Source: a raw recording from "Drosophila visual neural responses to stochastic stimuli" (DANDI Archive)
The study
Motion-detecting circuits compare visual signals with different delays. The authors altered ion channel expression in single cell types of the fly motion circuit to ask how input timing sets speed tuning. T4 (light edges) and T5 (dark edges) are direction-selective; T4 receives excitation from Mi1 and Tm3 and inhibition from Mi4 and CT1.

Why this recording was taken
It is one of many, across manipulations and controls, and was not chosen for what it shows. A living female fly overexpresses the potassium channel slowpoke in Mi1; T4 and T5 in the optic lobe express GCaMP6f (brighter when calcium rises), imaged by two-photon at 930 nm. Left: fluorescence. Right: dF/F against each pixel's 25th percentile in the clip, black -100%, white +267.9%. Clip 0-59.69 s, 195 frames, each averaging 4 raw frames (raw 1-780 of 12762), at a stated 13 Hz (the series header says 3 Hz, taken as an error). Smoothed; scale and orientation unknown. Visual stimuli were used, but those in this clip are not stored. Frames appear already motion-corrected: 109 raw frames were moved back, so black margins and jumps can occur. Stripes or uniform flicker are probably stray stimulus light.

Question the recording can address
Does T4/T5 calcium signal change during this minute and, if so, where and when?

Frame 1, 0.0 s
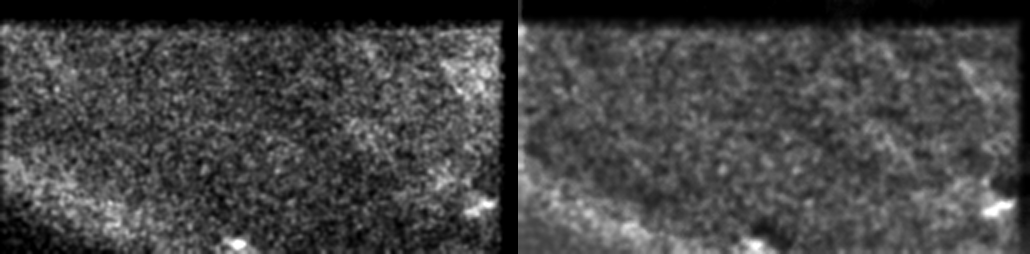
T4 and T5 neurons are the fly's first strongly direction-selective motion detectors, and GCaMP6f reports their calcium here. From other work, T4 dendrites in the medulla compare Mi1 and Tm3 excitation with Mi4 and CT1 inhibition arriving from neighbouring points in visual space. T5 does a similar job for dark edges in the lobula, and both send axons to the lobula plate, layered by preferred direction. An edge moving the preferred way brings these inputs together so that the cell depolarises and calcium enters. Slowpoke is a calcium-activated potassium channel; extra copies in Mi1 probably hasten its repolarisation, changing the timing of T4's input while leaving T5's inputs less directly affected.

At the start, the T4/T5 neuropil shows no clear focal calcium response: signal is low and grainy across most of the tissue, with a brighter band along one edge that probably holds denser labelled processes, though I cannot assign it to a layer. That band and two compact spots also rise above baseline, which could mean calcium. However, the spots sit beside dark patches in dF/F, and the margin shows this frame was shifted, so displaced bright tissue is the likelier cause there. One frame cannot separate resting from active cells.

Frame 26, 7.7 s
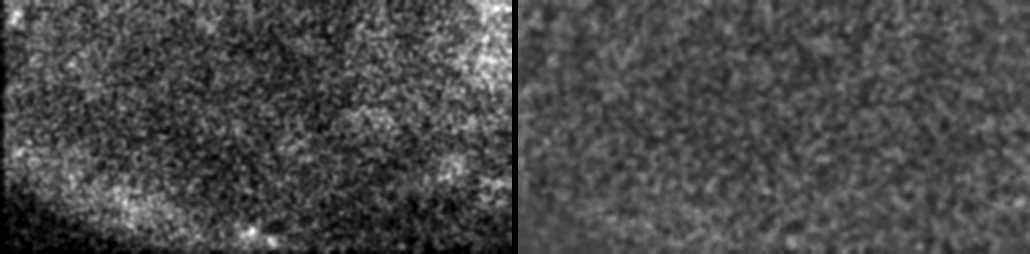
The T4/T5 neurons show no detectable calcium response in the sampled moments of these first eight seconds: dF/F stays flat and grainy from 1.2 s on, with no patch rising above the noise for more than one sampled frame. The band and compact spots still stand out in raw fluorescence but not in dF/F, so their brightness is a standing property of the tissue, probably densely packed labelled processes or more indicator, rather than ongoing activity. Their earlier dF/F excess is gone by 1.2 s, when the tissue is back in register, which strengthens the displacement explanation.

Quiet is plausible for these cells. From other work, T4 and T5 have low resting calcium and respond mainly to edges moving their preferred way across their small receptive fields. There may have been no such motion here, or responses too weak or brief to detect. Without a response, slowpoke's effect on Mi1 timing cannot be judged.

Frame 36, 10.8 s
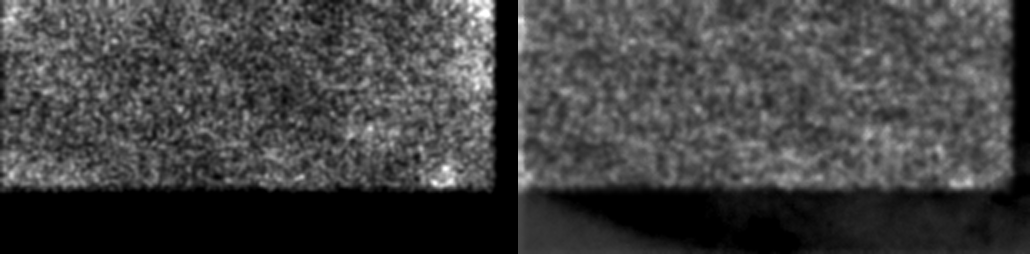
The recorded T4/T5 tissue is displaced here, and the neurons still show no broad calcium response. Tissue near the lower boundary is partly lost at 9.2 s, is back by 9.8 s and is cut off more severely at 10.8 s, when black margins mark where motion correction had no data. The dark dF/F wedge there is therefore missing neuropil, not inhibition. The tissue that remains keeps its usual pattern with a small sideways offset, so a large change of depth is unlikely. A living fly can shift its brain by moving its legs, proboscis or head muscles, though none of these is visible; the stored alignment could also have slipped.

One small structure, on the far side from the bright band, stands out in dF/F at 9.2 and 9.8 s and fades by 10.2 s. That could be calcium in a few T4/T5 processes, but the two compact spots also flare briefly at 8.6 and 9.8 s, so bright processes moving laterally are likelier. The structure lies in the missing region at 10.8 s, so its decay cannot be followed. The mild dF/F rise across the remaining tissue is in a displaced frame and is not firm evidence of activity.

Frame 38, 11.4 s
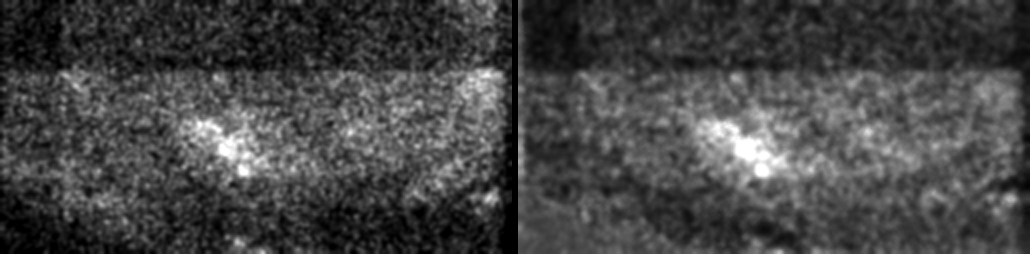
A group of T4/T5 processes is probably taking up calcium as a moving edge crosses their part of the visual field, the first strong response. Nothing stands out there at 10.8 s. By 11.1 s a bright cluster has appeared at the border of the missing region, and at 11.4 s a beaded diagonal streak lies slightly further into the neuropil, strong in raw fluorescence and reaching more than 2.5 times above baseline in dF/F. The optic lobe is retinotopic, and each column holds T4 and T5 cells of all four preferred directions (PMC5582866), so an edge reaching one part of the visual field should light up just such a compact cluster.

Tissue displacement alone is a weaker explanation. At 11.1 s the remaining tissue still shows its usual pattern, so the imaging plane has not clearly changed, and in two other slowpoke flies with few shifted images a similar patch enters the neuropil at nearly the same clock time. That points to a shared visual stimulus, although its record is not stored here. T4 cannot be told from T5 in the image. The dim upper strip at 11.4 s probably reflects averaging with missing data, not falling calcium.

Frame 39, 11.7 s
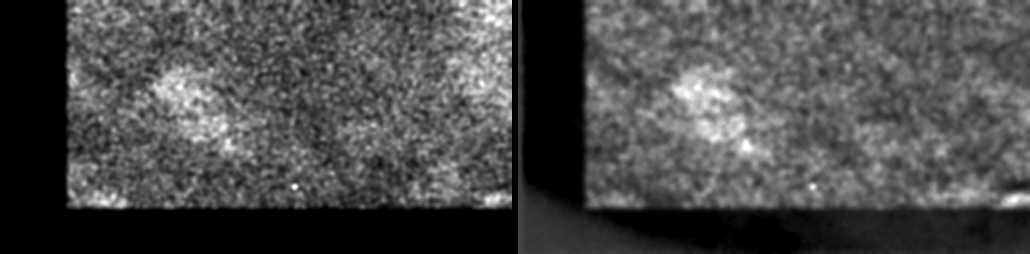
The T4/T5 response is moving on across the neuropil rather than fading in place. The bright diagonal group now lies clearly further from the lower boundary than at 11.4 s, and it is broader and less beaded. Earlier positions have dropped back as this one brightens, as expected if neighbouring retinotopic columns are activated in turn by an edge. Each group seems to hold its calcium signal only briefly, within what GCaMP6f can follow at this frame rate.

The tissue is displaced at the same time: wide margins on two sides hold no data. The pattern of the remaining tissue is nevertheless close to normal, with a sideways offset much smaller than the distance the patch has covered since 11.1 s, so drift alone does not carry it. The fly may be moving, or the bright patch may be pulling the stored alignment off. The bright patches along the cut lower edge are probably displaced labelled tissue, not new activity.

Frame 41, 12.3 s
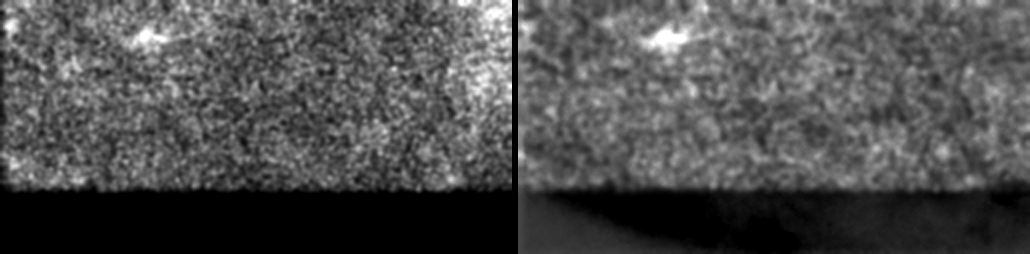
The T4/T5 calcium signal continues to travel across the neuropil, probably following an edge through the retinotopic map. The broad diagonal patch of 11.7 s gives way to a smaller oblique spot at 12.0 s and a compact, brighter one with a thin tail at 12.3 s, close to the margin opposite the lower compact spots. From 11.1 to 12.3 s the signal has moved in one direction at a little over half the imaged height per second. Different processes light up at each step, which is why the outline keeps changing.

The displaced tissue explains this poorly. Its remaining offset is roughly the same from 11.7 to 12.3 s and is far smaller than the path of the signal, and the standing tissue keeps broadly its usual pattern, so a succession of new focal planes is unlikely, though small depth changes are possible. No single group stays bright for long, so this is a sequence of brief local responses rather than one sustained calcium rise.

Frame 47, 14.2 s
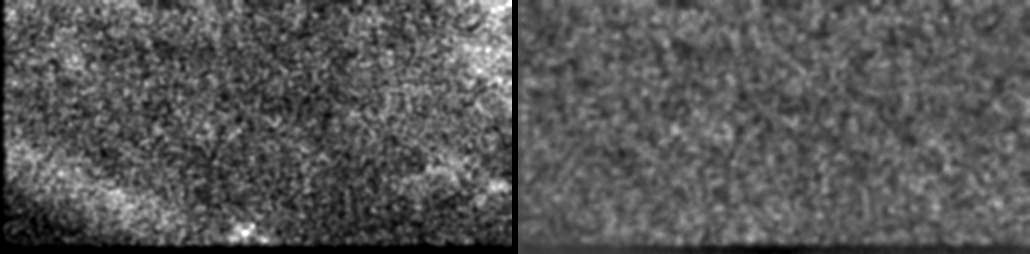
The travelling T4/T5 response ends near the margin it reached. The last bright neurite drops sharply between 12.3 and 12.6 s, is a faint streak at 12.9 s and cannot be separated from the noise by 13.2 s, staying at nearly the same place. The offset of the tissue is almost steady from 12.6 to 13.5 s, so sideways return cannot explain this fading. A fall over less than a second suits calcium being cleared and GCaMP6f dimming after the stimulus has passed these columns. The tissue remains displaced at 13.2 and 13.5 s without any bright streak, so displacement by itself does not create one.

At 13.8 s the frame mixes displaced and restored tissue. By 14.2 s the oblique band and a compact spot are back near the lower boundary, and dF/F has no local structure. Its even floor is higher than before the response. Stray light from a brighter stimulus screen would lift the whole field in this way, so the floor should not be read as sustained population activity.

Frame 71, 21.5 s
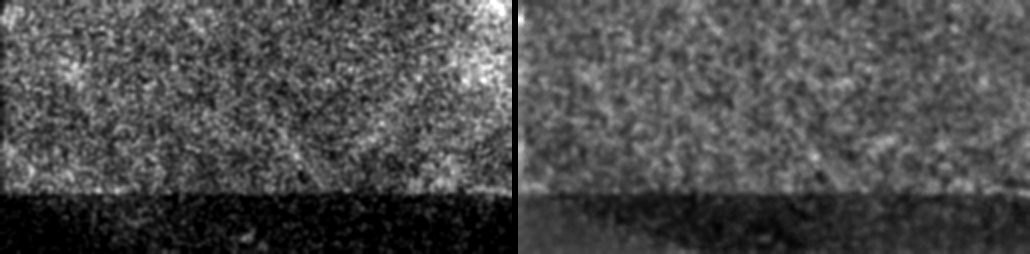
The T4/T5 population shows no local response for about six seconds, then the tissue is displaced again without a strong one. From 14.2 to 20.3 s the oblique band and compact spots hold their places, and no dF/F rise persists in one place. The even floor stays raised, as stray light from a bright screen would do. Brief flares at the spots and at a bright process on the opposite margin fit small shifts of standing labelled structures. An unchanging bright scene gives T4 and T5 no moving edge, so quiet is what motion detectors should show.

At 21.2 and 21.5 s the neuropil along the lower boundary is largely lost, but a faint compact spot remains near its usual place. The averaged frames therefore probably mix raw images with and without data there, so the dF/F drop is not inhibition. A thin oblique neurite, only weakly raised in dF/F, appears above the cut edge at 21.5 s and could be a displaced standing process or a weak calcium rise. This displacement brings no bright patch, so loss of tissue at the edges and strong flares can occur separately.

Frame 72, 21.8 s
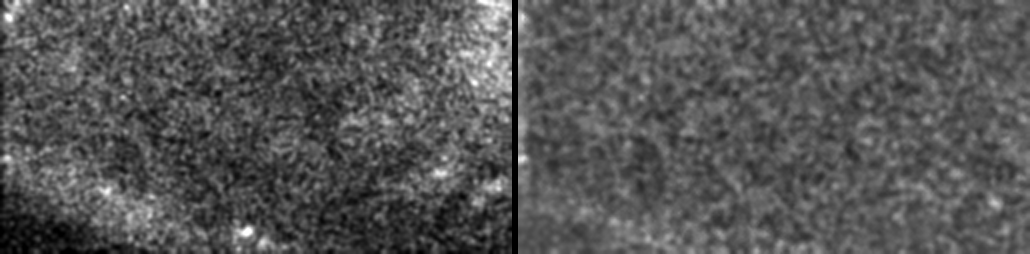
The brain image has returned to its usual position within about 0.3 s, and the T4/T5 population is without local response. The oblique band and the compact spot reappear together near the lower boundary. dF/F is flat there apart from a slight excess along the band's edge, as a small leftover offset of bright tissue would give. The dark strip at 21.5 s was therefore missing data, not silenced neurons.

The thin oblique neurite above the cut edge disappears in the same step. Its appearance only while the tissue was displaced suggests a standing labelled process that moved briefly into view. A weak calcium transient cleared by chance at that moment is possible, since GCaMP6f can fall appreciably in 0.3 s, but is less likely. It was far weaker than the bright, travelling signal of 11.1–12.3 s and gives no reason to explain that one in the same way.

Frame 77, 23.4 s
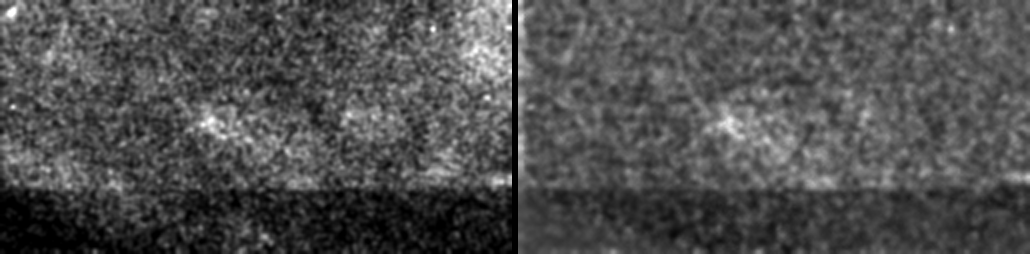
A second T4/T5 response begins near the lower boundary, before the tissue is visibly displaced, and moves inward. Through 22.5 s the neuropil stays flat. By 22.8 s a compact spot stands out in both raw fluorescence and dF/F, and at 23.1 s it is still there but broader and two-lobed. The oblique band and lower compact spot stay in register to within a few per cent of the field, and the tissue keeps its usual pattern, so neither drift nor a change of depth accounts for it. Calcium entry in a few neighbouring retinotopic processes is the better reading, with an onset within about 0.3 s.

By 23.4 s the earlier spot has dimmed and a diagonal patch lies further into the neuropil. This follows the same line as the response at 11.1–12.3 s, away from the lower boundary, so new columns are probably being recruited as another edge advances. The signal need not spread from cell to cell; each cell can respond to the edge when it arrives. The lower strip is partly lost at 23.4 s, which dilutes that average. The dim strip is missing data, not inhibition.

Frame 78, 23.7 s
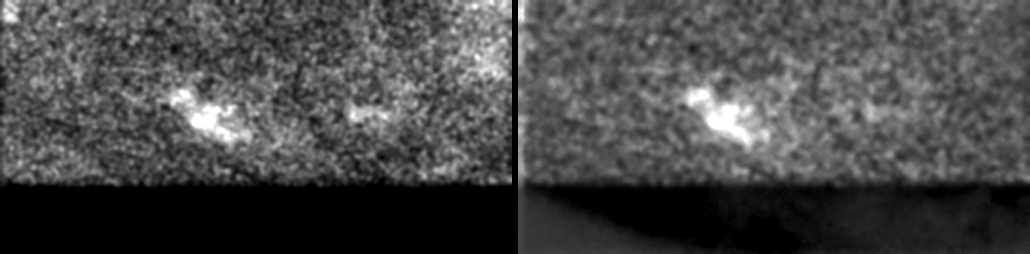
The second T4/T5 response reaches mid-neuropil and becomes very bright, probably as an edge crosses the columns represented there. The faint diagonal patch of 23.4 s becomes a beaded streak in nearly the same place, like a chain of swellings on neurites, more than 2.5 times above baseline, while most of the surrounding neuropil shows no local change. The strip below is now wholly missing. It was only dimmed at 23.4 s, so that frame probably averaged displaced and undisplaced images, and part of the apparent 0.3 s rise could be that dilution ending.

The streak lies on the line the response followed at 11.4–12.0 s. Its return fits the same retinotopic columns being activated again by motion along the same axis. Displacement accompanies it but did not start it, since the signal was already bright at 22.8 and 23.1 s with the tissue in place. A smaller patch nearby also sharpens in raw fluorescence but barely rises in dF/F.

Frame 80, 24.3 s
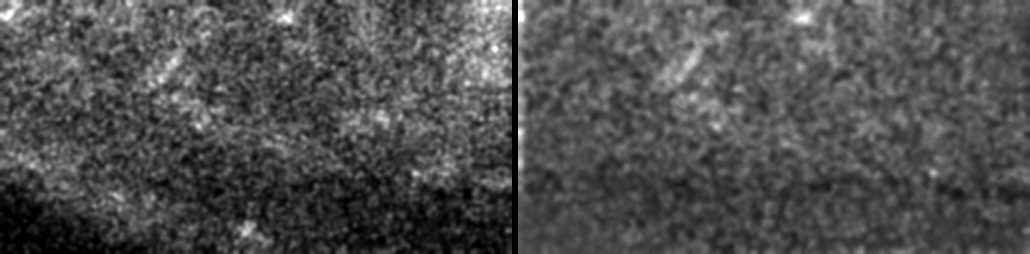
The T4/T5 response moves on towards the opposite margin, and each group of processes it leaves loses most of its signal within about 0.3 s. At 24.0 s the lower tissue is still missing to nearly the same depth, yet the beaded streak has given way to a dimmer crescent further along the path. The curved shape need not mean a new slice of the arbor: other columns are now active, while those lit at 23.7 s are clearing calcium as fast as GCaMP6f can show.

By 24.3 s the oblique band and lower compact spot are back, with dF/F there close to the surrounding level. A thin oblique neurite and a faint patch remain near the earlier streak, and a compact spot brightens at the opposite margin, where the travelling response would be leaving the field. The lower tissue is still slightly dim, so this average may include displaced images, and the remnants are not secure evidence of lingering calcium. From 22.8 to 24.0 s the signal covered about the same distance as the first response did, in the same direction and at about the same speed.

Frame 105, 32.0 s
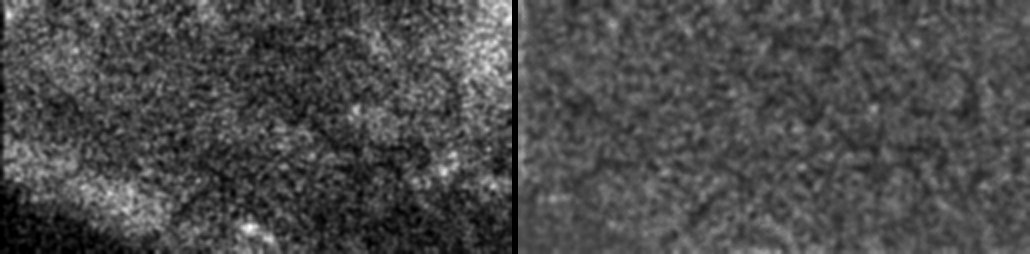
The T4/T5 population falls quiet and shows no detectable local calcium response through 32.0 s. The thin oblique neurite left at 24.3 s is gone by 25.5 s, and faint spots at the opposite margin fade between 24.6 and 25.2 s. At most a faint patch near the earlier streak remains at 25.5 s, and it has merged into the noise by 26.8 s. Clearance of calcium once the edge has passed accounts for this within about 1–2 s.

The even floor also drops from 24.6 to about 26 s, close to its level in the first ten seconds. Stray light from a screen turning dark again would do this, which makes the 22.8–24.3 s response a candidate for a dark edge and therefore for T5, though the stimulus is not recorded. The tissue then appears steady: the oblique band and lower compact spots hold their places, bright in raw fluorescence but flat in dF/F. With neither an edge nor a light change apparent, motion detectors at rest are the simplest reading, and it is a useful baseline for judging the two earlier responses.

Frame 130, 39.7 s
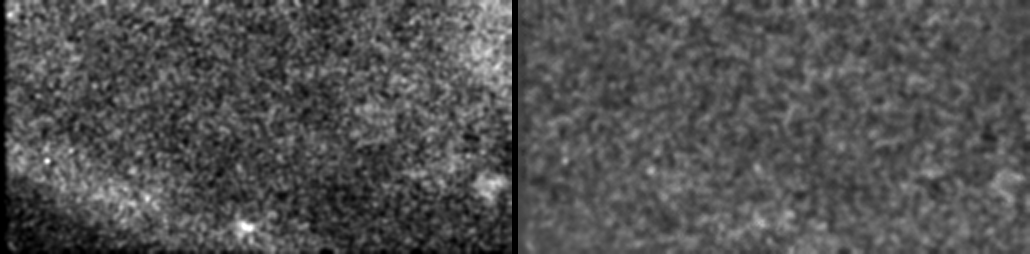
A third T4/T5 response sweeps across the neuropil in the opposite direction, from the margin that the first two reached towards the lower boundary. It starts as a faint patch at that margin at 32.9 s, is a beaded cluster at 33.2 s and a long diagonal patch at 33.5 s, becomes very bright in mid-neuropil at 33.8 s, dims further along at 34.2 s and is nearly gone by 34.5–34.8 s. Each group lights and fades in well under a second, and the front travels at a little over half the imaged height per second.

This is the clearest evidence so far for calcium entry. The oblique band and lower compact spot stay in register throughout, so drift cannot move the patch, and the surrounding tissue keeps its pattern, so depth change is unlikely. No tissue is missing until 33.8 s. At matching distances from the margin the path lies further from the oblique band than the outward one did. T4 and T5 axons of opposite preferred direction end in different lobula plate layers (PMC5582866), so a reversed edge would use a neighbouring layer in this way.

The floor rises again across this response, as stray light behind a bright edge would. From 35.7 to 39.7 s there is no further local response; small dF/F rises near standing spots at 39.7 s probably reflect slight shifts.

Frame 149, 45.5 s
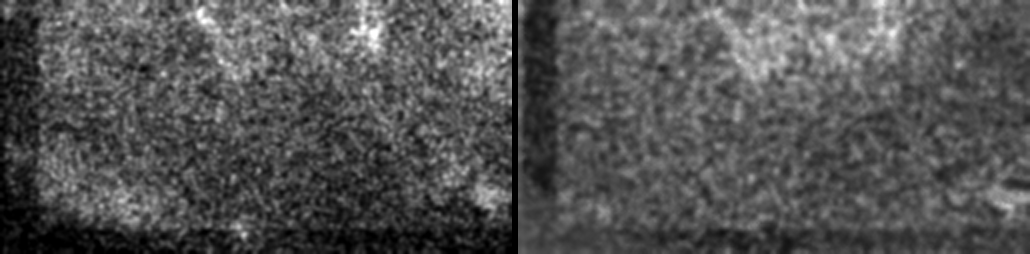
A fourth T4/T5 response enters from the margin opposite the lower boundary. Until 44.9 s there is no local response: faint thin streaks at 40.6 and 44.6 s do not persist. At 45.2 s several processes along that margin brighten strongly together, with no tissue missing and the oblique band and lower compact spot in place. At 45.5 s the signal is broader and dimmer and reaches further into the neuropil, with a few bright processes within it. This start matches the sweep of 32.9–34.5 s, which came from the same margin, so a moving edge activating neighbouring columns in turn is the likely cause.

The tissue becomes displaced only at 45.5 s, with a dim side margin and a dim lower strip. The calcium rise therefore came before the displacement, which may be movement of the fly or an alignment error. The averaged frame mixes positions, so part of the spread and dimming at 45.5 s may be blurring. The paired bright and dark marks at the compact spot near the side margin indicate leftover misalignment, not local activation beside inhibition.

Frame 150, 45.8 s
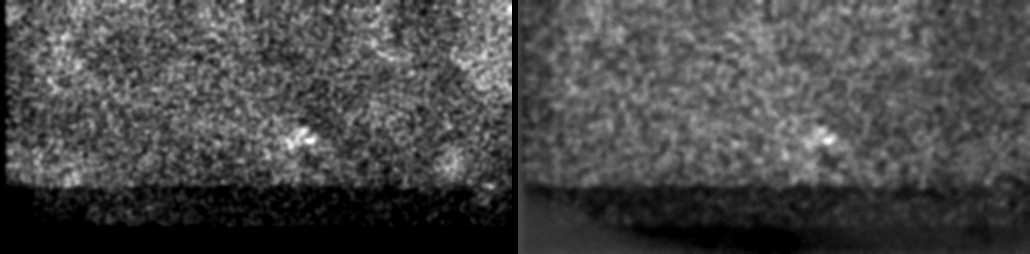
The fourth T4/T5 response appears to have moved on towards the lower boundary. Within 0.3 s the patch near the opposite margin has merged into the background, and a two-lobed spot stands out in raw fluorescence and dF/F deeper in the neuropil, close to the line the 33.2–34.2 s sweep followed. Neighbouring columns activated one after another by an edge would give this order. The step is larger than in the earlier sweeps and no trail joins the two sites, but the frames mix displaced images, so intermediate positions could have been blurred out.

The empty margin has largely shifted from the side to the bottom, and the surrounding tissue matches its usual pattern less well than in the earlier sweeps, so some depth change or mixing of positions cannot be excluded here. The dark lower strip is missing data, not inhibition. Comparison with another slowpoke fly supports the stimulus reading: with hardly any shifted images, its active patch crosses mid-neuropil in the same sense between 45.8 and 46.5 s.

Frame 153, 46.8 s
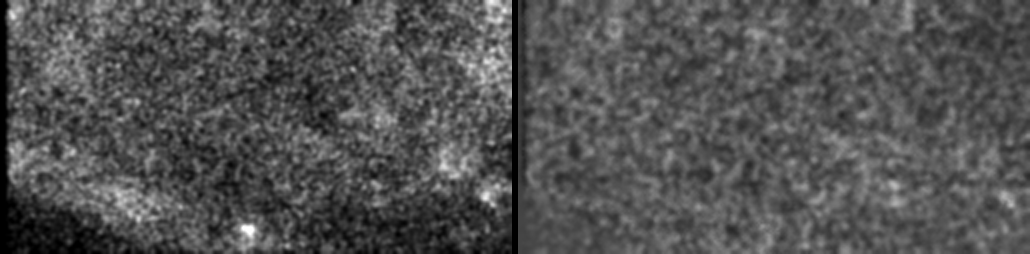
The fourth T4/T5 response peaks near the lower part of its path and is over by 46.8 s. The two-lobed spot of 45.8 s becomes a solid, very bright streak in the same place at 46.2 s, shrinks to two faint spots at 46.5 s and is gone by 46.8 s, when the oblique band and compact spot are back and no local dF/F excess remains. The order, first the opposite margin and then this deeper site, repeats that of the third response. Neighbouring T4 or T5 columns answering a passing edge in turn remain the likeliest cause.

Its height at each step is uncertain. The lower tissue is wholly missing at 46.2 s but only dimmed before and after, so partly displaced averages on either side could exaggerate the rise and fall. The surrounding tissue pattern is also disturbed, and a small change of focus may add to the brightness. These effects do not explain the strong start at 45.2 s, when the tissue was in place. GCaMP6f could rise and fall this quickly as the stimulus passes, and no activity outlasts it.

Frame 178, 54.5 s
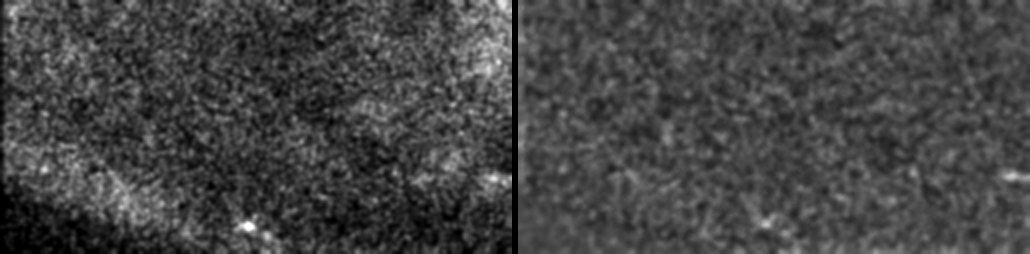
The T4/T5 population stays without a detectable lasting or widespread calcium response through 54.5 s. The even floor falls between 46.8 and about 48.5 s, as it did after the second response, which fits stray light disappearing behind a dark edge. It then stays low. The oblique band and lower compact spot hold their places, and no large strip of tissue goes missing. Like the earlier stretches between responses, this one suits direction-selective cells with no moving edge to detect.

A thin process in mid-neuropil is faintly raised at 48.0 s in both raw fluorescence and dF/F, but is not seen at 49.2 s. That could be a brief calcium rise or a neurite grazing the focal plane; one sample cannot decide. At 54.5 s the compact spots at the lower boundary and the side margin rise slightly in dF/F. Both are standing structures whose outlines vary over these seconds, so slight shifts or tilt are likelier than calcium entry, though local activity in them is possible.

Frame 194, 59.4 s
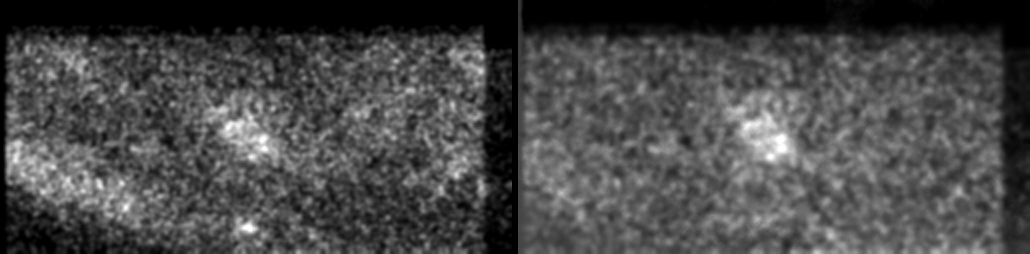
A fifth T4/T5 response begins near the lower boundary and moves inward, the same direction as the first two. Until 58.8 s the population shows only slight dF/F changes at the standing compact spots and isolated points that do not recur. At 59.1 s a faint, wide patch appears beyond the lower compact spot, and at 59.4 s a brighter patch with several beads lies further into the neuropil. Neighbouring columns responding in turn to another moving edge would produce this.

Tissue is missing along the top and one side, yet the oblique band and lower compact spot lie near their usual places, so sideways offset does not move the patch. The rest of the tissue also resembles its usual pattern, so a large depth change is unlikely, though a small one is possible. The mild dF/F rise across the remaining tissue may be stray light from a bright edge entering the screen, as seen with the first and third responses. If so, light-edge-sensitive T4 would be the better candidate, but the image alone cannot separate it from T5, and slowpoke's effect on timing cannot be judged without a matched control.

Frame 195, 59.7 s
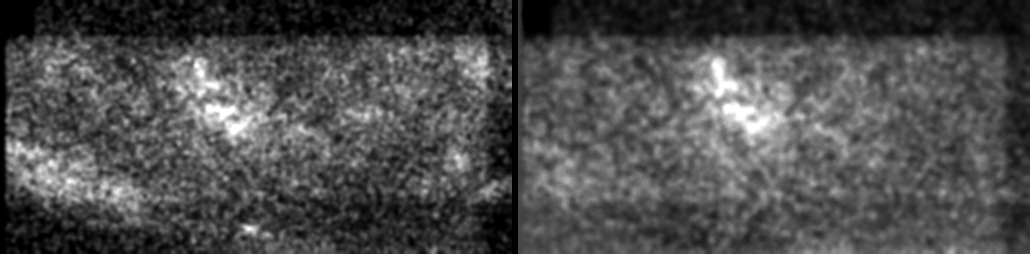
The fifth T4/T5 response keeps moving away from the lower boundary, so different columns are now active. The diffuse patch of 59.4 s becomes within 0.3 s a narrow, broken chain of bright segments lying further along the path, strong in both raw fluorescence and dF/F. The oblique band and lower compact spot stay near their usual places. A calcium rise confined to one set of processes should keep its outline, whereas an edge crossing the retinotopic map should light a succession of them, and this is what the steps at 59.1, 59.4 and 59.7 s show. The chain lies close to the path of the first two responses.

The dimmer strips along the top and bottom suggest that this average mixes different positions, which could distort the pattern somewhat. The clip ends with the chain still bright, so its decay is unknown. Over this minute, five brief responses have crossed the neuropil, two of them in the reverse direction, with quiet stretches between; this is how a population of local motion detectors should answer edges sweeping past the eye.

